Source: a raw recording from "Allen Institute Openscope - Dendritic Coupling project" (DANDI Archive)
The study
The collection asks whether coupling between apical dendrites and cell bodies of pyramidal neurons depends on how well visual input matches predictions. Awake, head-fixed mice, free to run on a wheel, were habituated to Gabor sequences and natural movies whose patterns were violated in later sessions.

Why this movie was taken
It is one recording of many, not chosen for what it shows, and has only habitual forward movies. Female mouse 662470 (Rbp4-Cre;Camk2a-tTA;Ai93, 88 days), lateromedial visual area. Layer 5 pyramidal neurons express GCaMP6f (brighter when calcium rises). Two planes were imaged together by two-photon: left, nominal 6 µm, aimed at apical dendrites; right, nominal 340 µm, aimed at cell bodies. A bright cell may ghost at the same spot in the other panel. 160 frames, 0-50.18 s, about 0.32 s apart, each averaging 3 raw frames (9.5 Hz), so fast events are blurred. Motion-corrected and denoised by the authors; fixed contrast set separately per panel, gamma 0.7; scale not recorded. 'Touch of Evil' plays at 0.8-9.8 and 10.8-19.8 s, 'flower' at 20.8-29.8, 30.8-39.8 and 40.8-49.8 s, with 1 s blanks between. Mean running speed is 1-4 cm/s in the bins from 15 to 27.5 s, otherwise 0.

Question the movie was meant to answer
Which structures in each plane change brightness, when, and is there any relation to the movies, running or the other plane?

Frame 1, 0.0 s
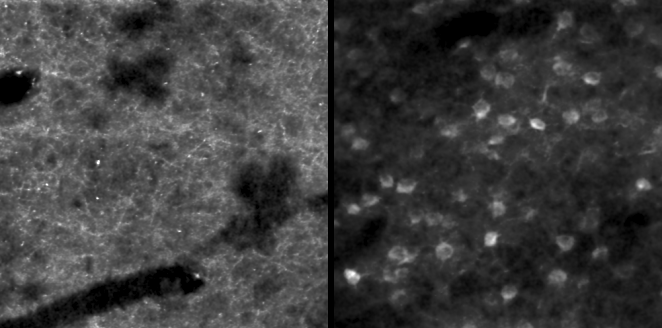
These are layer 5 pyramidal neurons caught at two levels. Each cell sends an apical dendrite up from its body to a branched tuft near the pia. From other work, basal dendrites receive much of the feedforward visual drive, while the tuft collects feedback and other long-range input. Back-propagating spikes and dendritic calcium spikes can link the two compartments, and GCaMP6f reports the resulting calcium entry. This recording samples that coupling during familiar movies only, so it can show ordinary activity but not a response to violated expectations.

In the superficial plane, fine GCaMP-filled processes form a dense mesh with scattered bright points, probably dendrites crossing the plane or swellings along them. Blood vessels exclude the indicator, leaving a long unlabelled channel and an oval gap; the irregular dim patches may be vessel shadows. In the deep plane, several dozen cell bodies stand out, many as rings because GCaMP stays largely out of the nucleus. No dendrite can be traced to its own soma between the planes.

The mouse is still and the first movie has not begun. A few somata are much brighter than their neighbours, but one frame cannot separate recent spiking from high expression or better focus.

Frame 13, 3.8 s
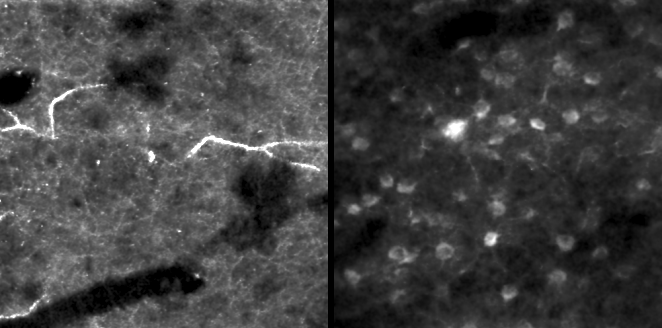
Soon after 'Touch of Evil' starts, individual neurons fire one after another, with no common response at movie onset. One soma flares at 2.2 s, a second joins at 2.5 s and a third saturates at 2.8 s. Each loses more than half of its rise within about 0.7 s, as expected for GCaMP6f after a brief burst. A short superficial branch lights up with the first of them, away from its ghost position; one coincidence proves little. Then a soma that began rising at 3.2 s becomes the brightest in the deep plane, and fine processes around it light up, probably its dendrites.

One frame behind that soma, long branched dendrites in the superficial plane brighten at 3.5 s and peak at 3.8 s. One had been faintly visible since 0.6 s. Lighting up together on both sides of a bright spot, they could be one apical tuft undergoing widespread calcium entry, through a dendritic spike, back-propagating spikes or both. The flaring soma may be its source, but coincidence does not prove it, and the signals are not at matching ghost positions.

The brightest soma at 0.0 s, at the plane's edge, dimmed by 0.6 s, so it was probably ending a transient.

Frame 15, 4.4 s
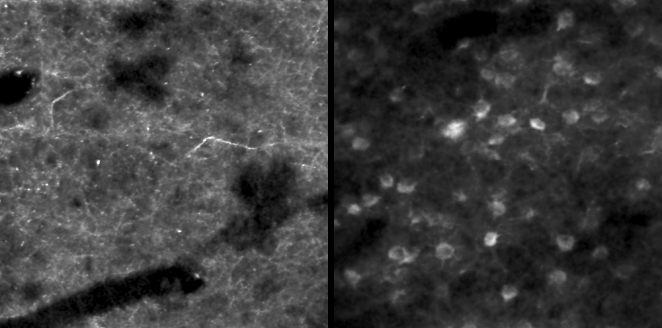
The tuft's calcium signal is now collapsing: with no new burst, pumps and exchangers are probably clearing calcium, and GCaMP6f dims as it lets go. All the lit branches, including the one along the large vessel, weaken together at 4.1 s and are mostly back in the mesh by 4.4 s. The bright spot between them fades on the same schedule, while other bright points stay constant. That favours one neuron's tuft, with the spot perhaps its trunk or a branch crossing the plane, though synchronous cells remain possible.

Decay is uneven. The bent, thicker stretch stays visible while its finer daughter branches nearly vanish, as expected if thin processes, with more membrane per volume, clear calcium faster; a brighter starting signal or better focus could also explain it.

The flaring soma dims more slowly and is still the brightest in its plane. Slower somatic clearance or continued spiking would both fit, so the mismatch neither confirms nor excludes it as the tuft's source. Other somata barely change.

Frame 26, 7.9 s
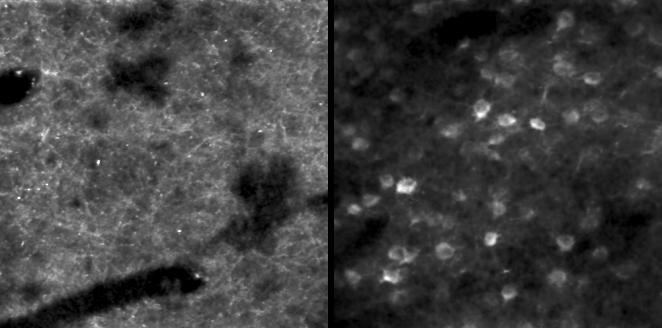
Activity has passed to other layer 5 neurons while the earlier one recovers. The soma that flared during the tuft event declines steadily and is near its neighbours' level by about 6.3 s. Its slow, smooth fall fits clearance after a strong burst, without needing continued spiking.

A soma near the plane's edge brightens at 5.7 s, fades through 7.3 s and rises again at 7.9 s, suggesting two separate bursts. At 7.9 s a previously quiet soma jumps to become the brightest, and two neighbouring somata farther off rise modestly. Most other cells hold steady, so this is a small subset, perhaps sharing input from the movie; one showing cannot establish that.

No tuft-wide signal accompanies these somata, though their tufts may lie outside the thin superficial plane. The bent dendrite is back to the faint level it had before its event by about 5.4 s, so its calcium cleared within about 1.6 s of the peak. It dims a little further around 7.3 s, as scattered points appear elsewhere by 7.9 s; a slight shift in depth or a lower resting calcium would both fit that small change.

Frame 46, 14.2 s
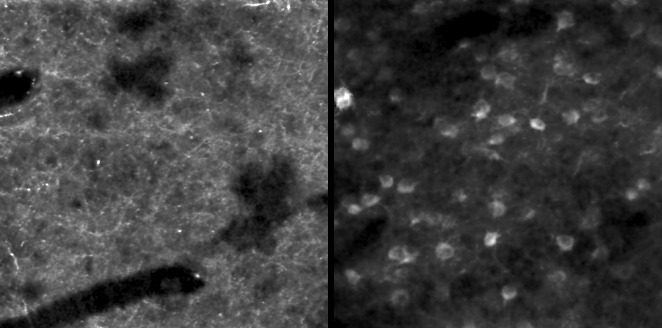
Layer 5 activity remains sparse, and different neurons take turns, now with superficial dendrites joining in. The soma that jumped at 7.9 s is down by 8.8 s, when another near the plane's edge becomes by far the brightest; it is mostly back by 10.1 s, fitting two brief bursts. A haze at the matching superficial spot at 8.8 s is probably that soma's ghost.

The blank and the restart of 'Touch of Evil' pass without a shared response at 10.1 to 12.0 s. At 12.3 to 12.6 s two somata burst strongly. One is the soma that flared at 2.2 s, about 1.5 s into the movie both times, but two showings cannot establish a visual response.

At 13.3 s short superficial stretches light up as a bright patch on the edge of one deep soma rises. That soma's ring burst at 2.5 and 10.7 s without them, so the patch may be a second, overlapping cell. They are gone by 14.2 s, replaced by branches near the plane's margins that peak with a previously near-invisible edge soma, its fine processes visible. These branches could be its tuft; they do not match its ghost position, but no trunk links them. The mouse is still not running, so locomotion is not needed for these events.

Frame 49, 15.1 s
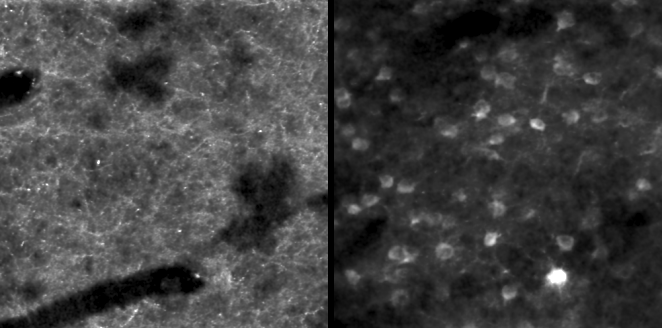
A layer 5 neuron is firing an unusually strong burst, or a run of bursts. Its soma is a dim ring at 14.2 s, brightens at 14.5 s, then saturates the display at 14.8 and 15.1 s. Several short processes now radiate from it, probably proximal dendrites sharing the calcium rise. The build-up over successive frames suggests continued spiking rather than one brief event. Superficial haze at the matching spot is probably its ghost, and since the ghost is not saturated it shows calcium levelling off: it barely grows from 14.8 to 15.1 s. A short branch beside the large vessel brightens at 15.1 s, but nothing links it to this cell.

The edge soma still holds over half of its rise at 14.8 s, whereas the superficial branches lit with it had mostly faded by then. Faster clearance in thin dendrites would fit, but so would unrelated cells.

Another soma emerges by 15.1 s. The large rise began before the first running bin, so running did not obviously trigger it, though preparatory arousal remains possible.

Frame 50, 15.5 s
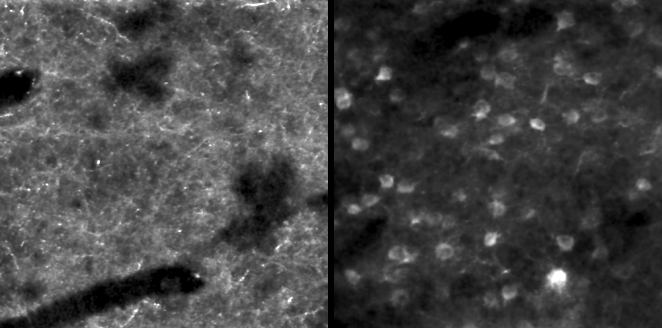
Calcium is now rising in many superficial processes at once, unlike the earlier events confined to one or a few dendrites. Between 15.1 and 15.5 s separate branches light up near the plane's upper margin, beside the oval vessel gap and on the far side of the large vessel, while the mesh between them brightens more modestly. Several bright points and the vessel outlines hold steady, which argues against a simple depth shift, although running can move the brain. The branches are too scattered to assign to one tuft, so several neurons are probably involved.

One branch at the upper margin also lit at 14.2 s, and the edge soma that fired then rises again now. A second pairing makes that soma a better candidate parent. A few other deep somata on the same side brighten too, but most barely change. The strongly bursting soma is starting to dim, with its surrounding processes fading, so clearance is probably overtaking calcium entry.

This coincides with the first running bin. One model has locomotion releasing pyramidal cells from inhibition, but in V1 somatostatin cells were found more active during running with visual stimulation, which challenges it [PMC5030095]. Either way, one onset during an ongoing movie cannot establish a cause.

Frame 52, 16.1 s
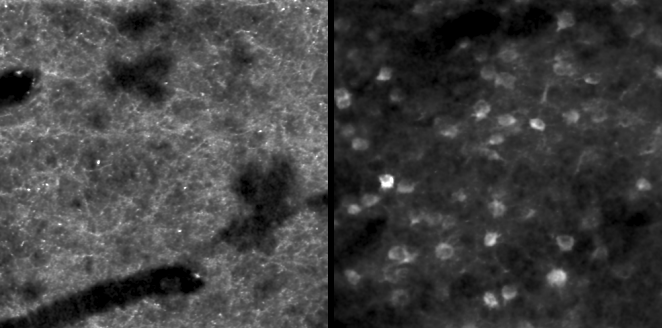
The superficial calcium event is ending while firing moves to other layer 5 neurons. The branches along the plane's upper margin, beside the oval gap and across the large vessel fade sharply by 15.8 s and mostly merge back into the mesh by 16.1 s. So calcium entry there was brief. The current bin's mean speed still indicates running, which weakens the idea that locomotion sustains a dendritic rise, though arousal at its onset could have contributed.

In the deep plane, a modest soma jumps to the brightest by 15.8 s and eases slightly by 16.1 s, fitting a short burst. Another, beside a steady neighbour, emerges at 15.8 s and stays bright. The edge soma paired with the upper-margin branch peaks again at 15.8 s, one frame after that branch, whereas at 14.2 s the two peaked together. These rises follow the superficial peak, but with no traced trunk and slower somatic signals, order alone cannot show that tufts drove them. A few superficial points near the first soma's matching spot may include its ghost.

The strongly bursting soma keeps dimming, as do several somata that had brightened together, consistent with clearance after reduced spiking.

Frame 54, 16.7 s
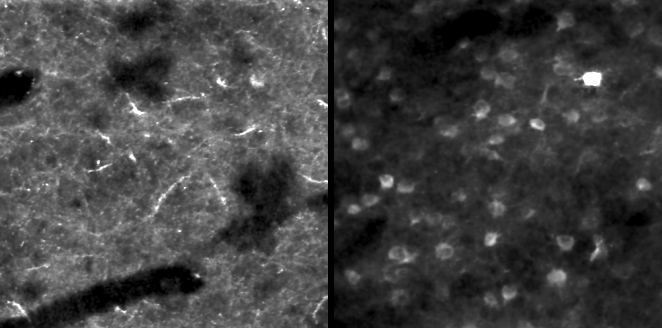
A second, stronger wave of calcium is entering many superficial dendrites while one layer 5 neuron fires an intense burst. A few branches below the upper shadowed patch and one farther across the plane brighten at 16.4 s. By 16.7 s they intensify, joined by long and short segments across the field, including beside the large vessel. They are too scattered to count as one tuft with confidence.

The dim, crescent-shaped soma barely changes at 16.4 s, then saturates at 16.7 s with a short process lit, probably a proximal dendrite. The superficial spot matching it may be its ghost. A second soma and its processes also brighten. The early branches precede the large somatic rise, which would fit dendritic input promoting spiking, but faster calcium signals in thin dendrites or unrelated cells would too. Most somata hold steady or dim, so recruitment stays selective.

The mean-running bin continues: brief waves recurring favour episodic drive, possibly permitted by arousal, over a sustained locomotor rise.

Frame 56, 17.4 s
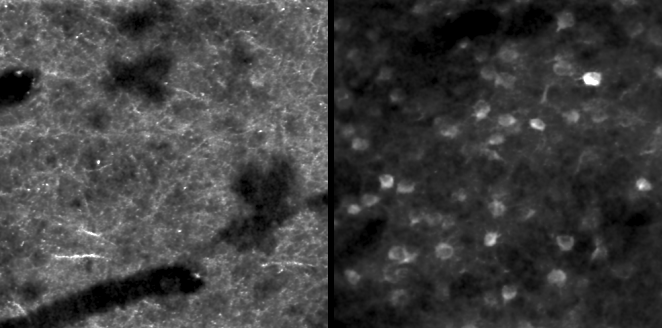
The second dendritic wave is collapsing as a smaller set of branches takes over. Most of the branches lit at 16.7 s, including the two long segments at mid-plane, weaken by 17.0 s. A short branch below the shadowed patch holds its signal until then and fades by 17.4 s. Such unequal timing suits several neurons, or branches with different calcium loads and clearance. Meanwhile two segments above the large vessel and one beyond its tip light up at 17.0 s and remain bright at 17.4 s, so calcium entry is moving among dendrites during the same running bin.

The intensely bursting soma is still saturated at 17.0 s, then dims. The superficial spot at its matching position nearly vanishes with it, supporting the ghost reading. The second flaring soma and its processes also fade, while a soma near the plane's edge brightens modestly. That rise overlaps the new branches, but nothing shows they belong to the same cell.

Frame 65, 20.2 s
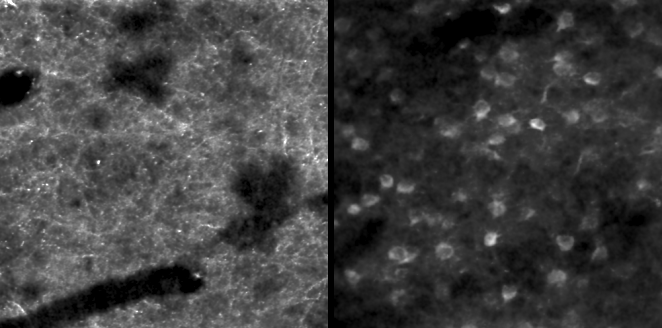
Calcium entry keeps hopping between superficial dendrites, with only a short lull, while the mouse is still in a running bin. The segments above the large vessel have mostly faded by 17.7 s, when a short branch beside the shadowed patch flares. That branch is dim by 18.3 s, replaced by two separate branches near the upper margin, which largely fade by 18.9 s. One of them also lit in the wave at 15.5 s, so the same dendrite is recruited twice within this running bout. Short stretches at mid-plane and near the side margins then brighten at 19.3 to 19.9 s. Such brief, separate turns fit local or single-tuft events better than one shared wave.

In the deep plane, the intensely bursting soma returns to a ring by 18.3 s and the edge soma declines too, as expected for clearance. Another soma rises as the upper-margin branches fade, peaks at 18.9 s and is mostly back by 19.3 s, probably a short burst; no trunk ties them.

An edge soma beside the deep vessel flares at 19.9 s and is dimming by 20.2 s, in the blank. Then processes begin to emerge under the shadowed patch, above the large vessel and at the far margin. The vessel outlines stay put, so this is probably new calcium entry. No shared somatic response to movie offset is evident.

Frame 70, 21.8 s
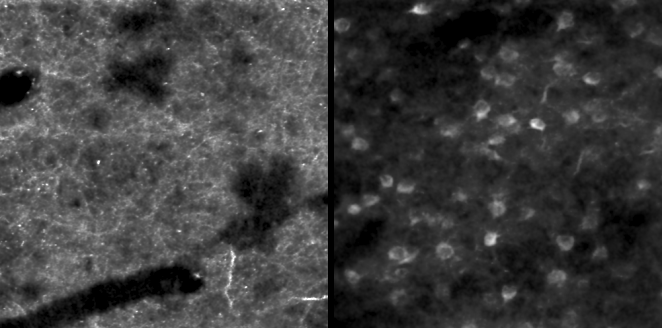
A calcium event spreads through many superficial dendrites during the blank, then ends as 'flower' begins, so no movie needs to be playing to drive it, though a delayed response to the offset at 19.8 s is possible. At 20.5 s, branches flare under the shadowed patch, above the large vessel and along the far margins. They have faded sharply by 20.8 s and are nearly lost by 21.1 s; several were already rising at 20.2 s. No soma flares with them, and the edge soma beside the deep vessel is dimming. In V1 layer 5, nearly all tuft events were also seen at the soma [PMC6974354], so parent somata outside the imaged field are likelier than purely dendritic calcium entry.

After onset, single neurons fire in turn. A corner soma brightens at 21.1 s, peaks at 21.5 s with a branch at one superficial margin, and both fade by 21.8 s. Another soma at the plane's edge flares at 21.5 s. A dendrite beyond the vessel tip and a separate marginal branch then peak at 21.8 s, the second having already been well lit at 21.5 s. They overlap the edge soma's burst, but no trunk links them. Running continues, so arousal may contribute.

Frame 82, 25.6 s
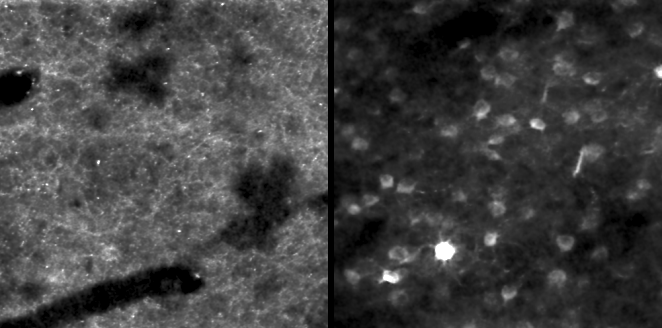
Layer 5 firing now builds while the superficial dendrites fall quiet, the reverse of the dendritic event in the blank. The dendrite beyond the vessel tip dims by 22.4 s as short branches light up above the vessel and near the oval gap. These are gone by 23.0 s, and no comparable branch appears in the later frames. The edge soma that flared at 21.5 s dips at 22.1 s and re-brightens at 22.4 to 22.7 s, so it probably fires a second burst.

One soma saturates at 24.3 s beside a brightening cluster and is nearly back by 24.9 s, a short, strong burst. By 25.6 s a ring-shaped soma saturates with radiating proximal dendrites, and a lower neighbour and a far-edge soma also flare. Elsewhere, a nearly invisible soma and the thick process touching it brighten together, probably one cell and its proximal dendrite.

Superficial haze matching the saturated somata at 24.3 and 25.6 s is probably ghost. Their tufts may lie outside the plane, or calcium may not have invaded them: in V1 layer 5, about 40% of somatic events were lost on the way to the tuft [PMC6974354]. Running continues, so it does not guarantee dendritic events.

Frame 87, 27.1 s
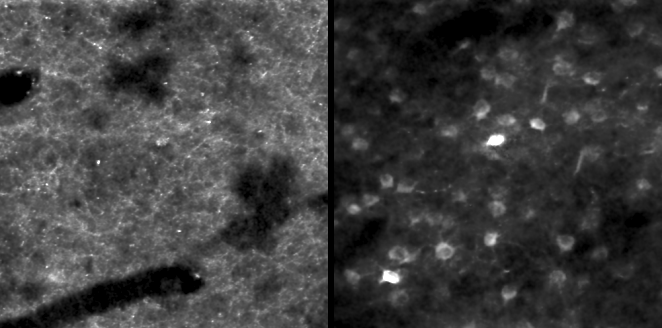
Brief calcium entry returns to a few superficial dendrites while layer 5 firing passes to new neurons. At 26.2 s a long, thin dendrite beyond the vessel tip, a separate branch near the far margin and a forked one nearer mid-plane light up within one frame. All three hold most of their signal at 26.5 s and are lost together by 26.8 s. Each brightens along its length, suggesting branch-wide entry rather than a hot spot, and the shared schedule fits one tuft. One soma flares at 26.2 s and fades by 26.8 s with them, so it could be the parent cell, but no trunk confirms it.

The ring-shaped soma saturates until 25.9 s, then dims sharply by 26.2 s as its proximal dendrites fade, so its burst has probably ended. The faint soma and its thick process decline together more slowly, supporting one cell. The lower neighbour stays bright, fitting continued or repeated spiking. By 27.1 s another soma, only slightly raised at 26.8 s, saturates abruptly; the superficial spot matching it is probably ghost.

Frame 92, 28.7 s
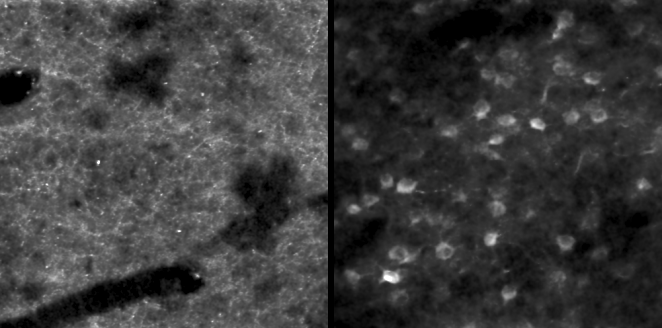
Layer 5 firing carries on as brief, separate bursts after the last running bin ends at 27.5 s, so these cells do not need ongoing locomotion. The soma saturated at 27.1 s has lost about half of its rise by 27.8 s and most by 28.4 s, and the superficial spot matching it fades too, supporting the ghost reading.

A dim, crescent-shaped soma then saturates at 27.8 s with fine processes lit beneath it, probably proximal dendrites, and declines to near its earlier level by 28.7 s. The beaded process beside it has been brightening slowly since about 22 s and hardly changes with this burst, so it may belong to another cell, perhaps as an axon. The persistently bright lower soma dims until 27.8 s and re-brightens at 28.1 s, which favours repeated bursts over slow clearance alone. Another soma flares at 28.1 s and is back by 28.7 s, when a soma near the upper edge has a brighter process below it.

Superficial dendrites stay mostly quiet. Only small spots below the shadowed patch and beyond the vessel tip flash at 28.1 s, coinciding with the somatic rises but not linked to them. Somatic bursts again occur without widespread tuft calcium in this plane.

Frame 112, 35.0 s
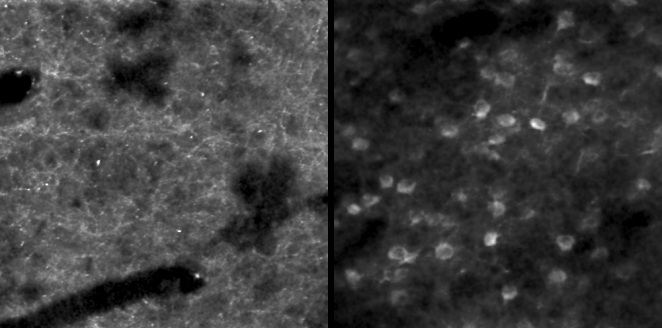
Layer 5 neurons finish a run of strong bursts, then settle into near quiet during the second 'flower' showing. A previously dim soma rises at 29.0 s and saturates by 29.4 s with fine proximal dendrites radiating from it; haze at its matching superficial spot is probably ghost. Superficial branches below the large vessel, away from that spot, flash at 29.0 to 29.4 s and are gone by 29.7 s, so they could be this cell's tuft. The persistently bright lower soma is strong again at 29.7 s but has nearly vanished by 30.9 s. Its low resting signal supports repeated bursts rather than high expression. A soma in a cluster peaks near 31.2 s, just after movie onset, but most neighbours do not join it.

At 32.5 to 33.1 s the branches near one superficial margin that lit at 13.3 s light up again, more strongly, as does the bright patch on the edge of the same deep soma; both are back by 34.1 s. This recurrence points to one tuft, or cells sharing an input, though no trunk links them. The mouse is still, so strong dendritic calcium entry does not require running.

The beaded process fades slowly until about 34 s, following its own course rather than the soma bursts beside it.

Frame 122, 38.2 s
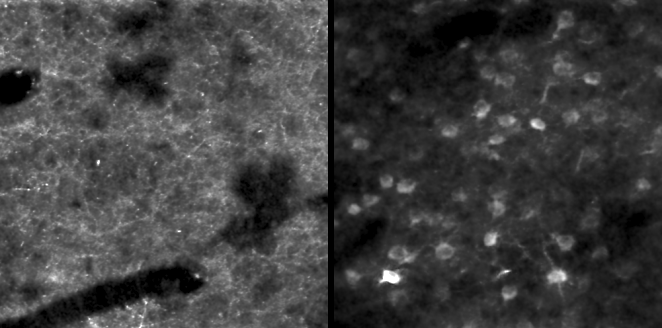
Near quiet gives way to renewed bursting in a few layer 5 neurons, with the mouse still and 'flower' still playing. A barely visible soma near the plane's lower edge flares by 35.7 s, eases at 36.3 s, brightens again by 36.9 s and saturates at 38.2 s. These re-rises favour repeated bursts over one slow clearance. At 35.7 s the thick process with its faint soma and an edge soma also brighten. All of these had flared together near 25.6 s, at the same point in the first showing, about 4.5 to 5 s in. That could be a response to the scene, but two showings are too few to establish it. A short mid-plane superficial branch appears too and is mostly gone by 36.0 s.

Another soma dims to a faint ring by 37.6 s, then flares at 38.2 s with thin dendrites extending from it above and below, so calcium probably spread well into its proximal arbor. A short process farther off brightens too, but its parent is unclear.

Superficial branches below the large vessel light up at 38.2 s. They are those that flashed with this same soma at 29.0 to 29.4 s, and they do not match its ghost position, so they are probably its tuft or share its input, though no trunk is seen. Most somata stay steady, so recruitment remains sparse.

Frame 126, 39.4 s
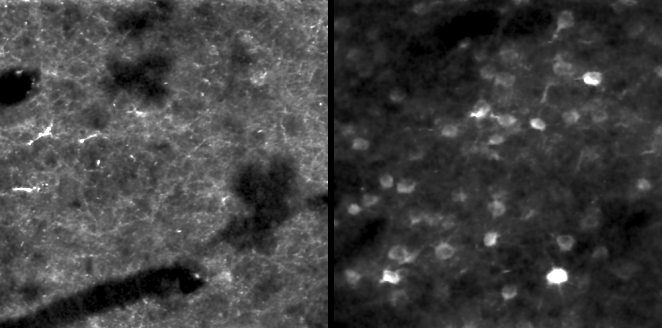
A layer 5 neuron completes a strong burst while calcium entry moves to other superficial dendrites. The soma with the lit thin dendrites saturates by 38.5 s; its processes peak with that jump and are nearly lost by 39.4 s, while the soma stays bright. Faster clearance from thin dendrites would fit. Haze beside the large vessel's tip is at its ghost position and dims after 38.8 s, suggesting that calcium is already falling behind the saturation. The superficial branches below the vessel also peak at 38.5 s and vanish by 39.4 s. Ghost and branches are both stronger than at 29.4 s, so a larger burst comes with more calcium in the likely tuft.

At 38.8 s two short branches ignite and a beaded one strengthens, the group already seen at 13.3 and 32.8 s. They peak at 39.1 s and persist through 39.4 s, again with the bright patch and sideways process on the edge of the same soma, a repeated candidate parent.

At 39.4 s the soma that burst at 16.7 s flares, with probable ghost haze. A streak below the shadowed patch and branches around the broad dark patch light with it; these segments were part of the 16.7 s wave, so some of that wave may be this cell's tuft. The mouse remains still, so strong activity in both compartments again occurs without running.

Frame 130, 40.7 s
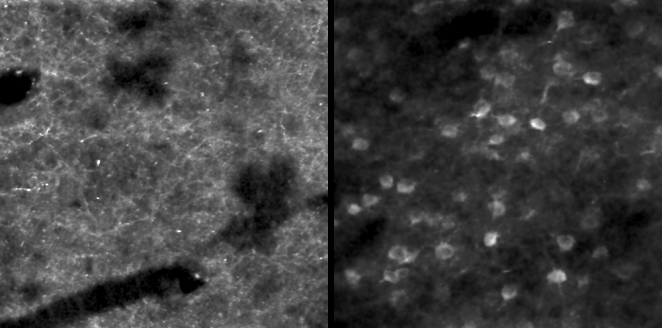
Calcium entry stops in most of the recently active cells as 'flower' gives way to the blank, and clearance takes over. The two superficial branches and the beaded one are already declining at 39.8 s, fall further together at 40.1 s and leave faint traces by 40.7 s. That shared timing favours one tuft, or synchronous cells. The soma with the sideways process fades in parallel, keeping it a candidate parent. The short streak below the shadowed patch lies near that soma's matching position, but no streak appeared there when the soma was equally bright at 32.8 s. The streak instead peaks at 39.8 s and vanishes with the soma that burst at 16.7 s, as it did then, so it is probably a real dendrite, perhaps of that cell.

That soma and the lower-edge soma peak around 39.8 s and are much dimmer by 40.7 s. Superficial haze matching the first has gone by 40.1 s. The earlier saturated soma finally drops too.

Firing does not stop with the movie: one soma flares at 40.1 s and falls by 40.4 s, and a small one beside the fading soma appears briefly. The offset may coincide with bursts ending anyway, since these cells show no common switch-off.

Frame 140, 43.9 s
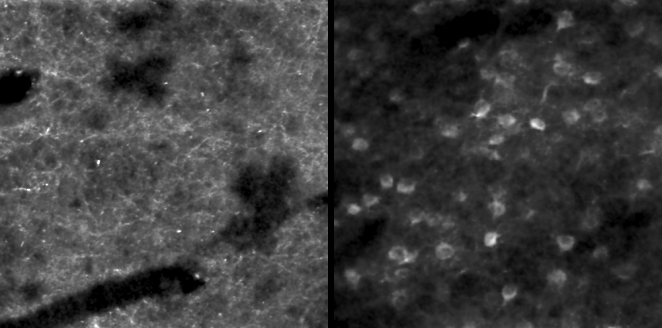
The same superficial branches fire again, which points to one tuft, or cells sharing an input, being driven repeatedly. As 'flower' restarts, the two short branches and the beaded one that collapsed near 40.1 s rise modestly at 41.3 s, ease by 42.0 s, then flare more strongly at 42.6 to 42.9 s and are nearly back in the mesh by 43.9 s. Two separate calcium entries fit this better than one sustained signal. The bright patch on the soma with the sideways process follows both rises, most clearly at 42.9 s, and fades with them. With the earlier matches at 13.3, 32.8 and 39.1 s this strengthens it as candidate parent, and the branches are away from its ghost position, though no trunk confirms the link.

A separate lower soma rises at 41.3 s, saturates at 41.7 s and is close to baseline by 42.9 s, fitting a brief, strong burst; haze by the vessel tip at its matching spot is probably its ghost. Branches at two opposite superficial margins light only with this burst, at 41.3 to 41.7 s, so they may be its tuft, though one pairing is weak evidence. An upper-edge soma flares at 42.9 s. Most others stay steady or keep clearing calcium, so movie onset again recruits no common response, and the mouse is still.

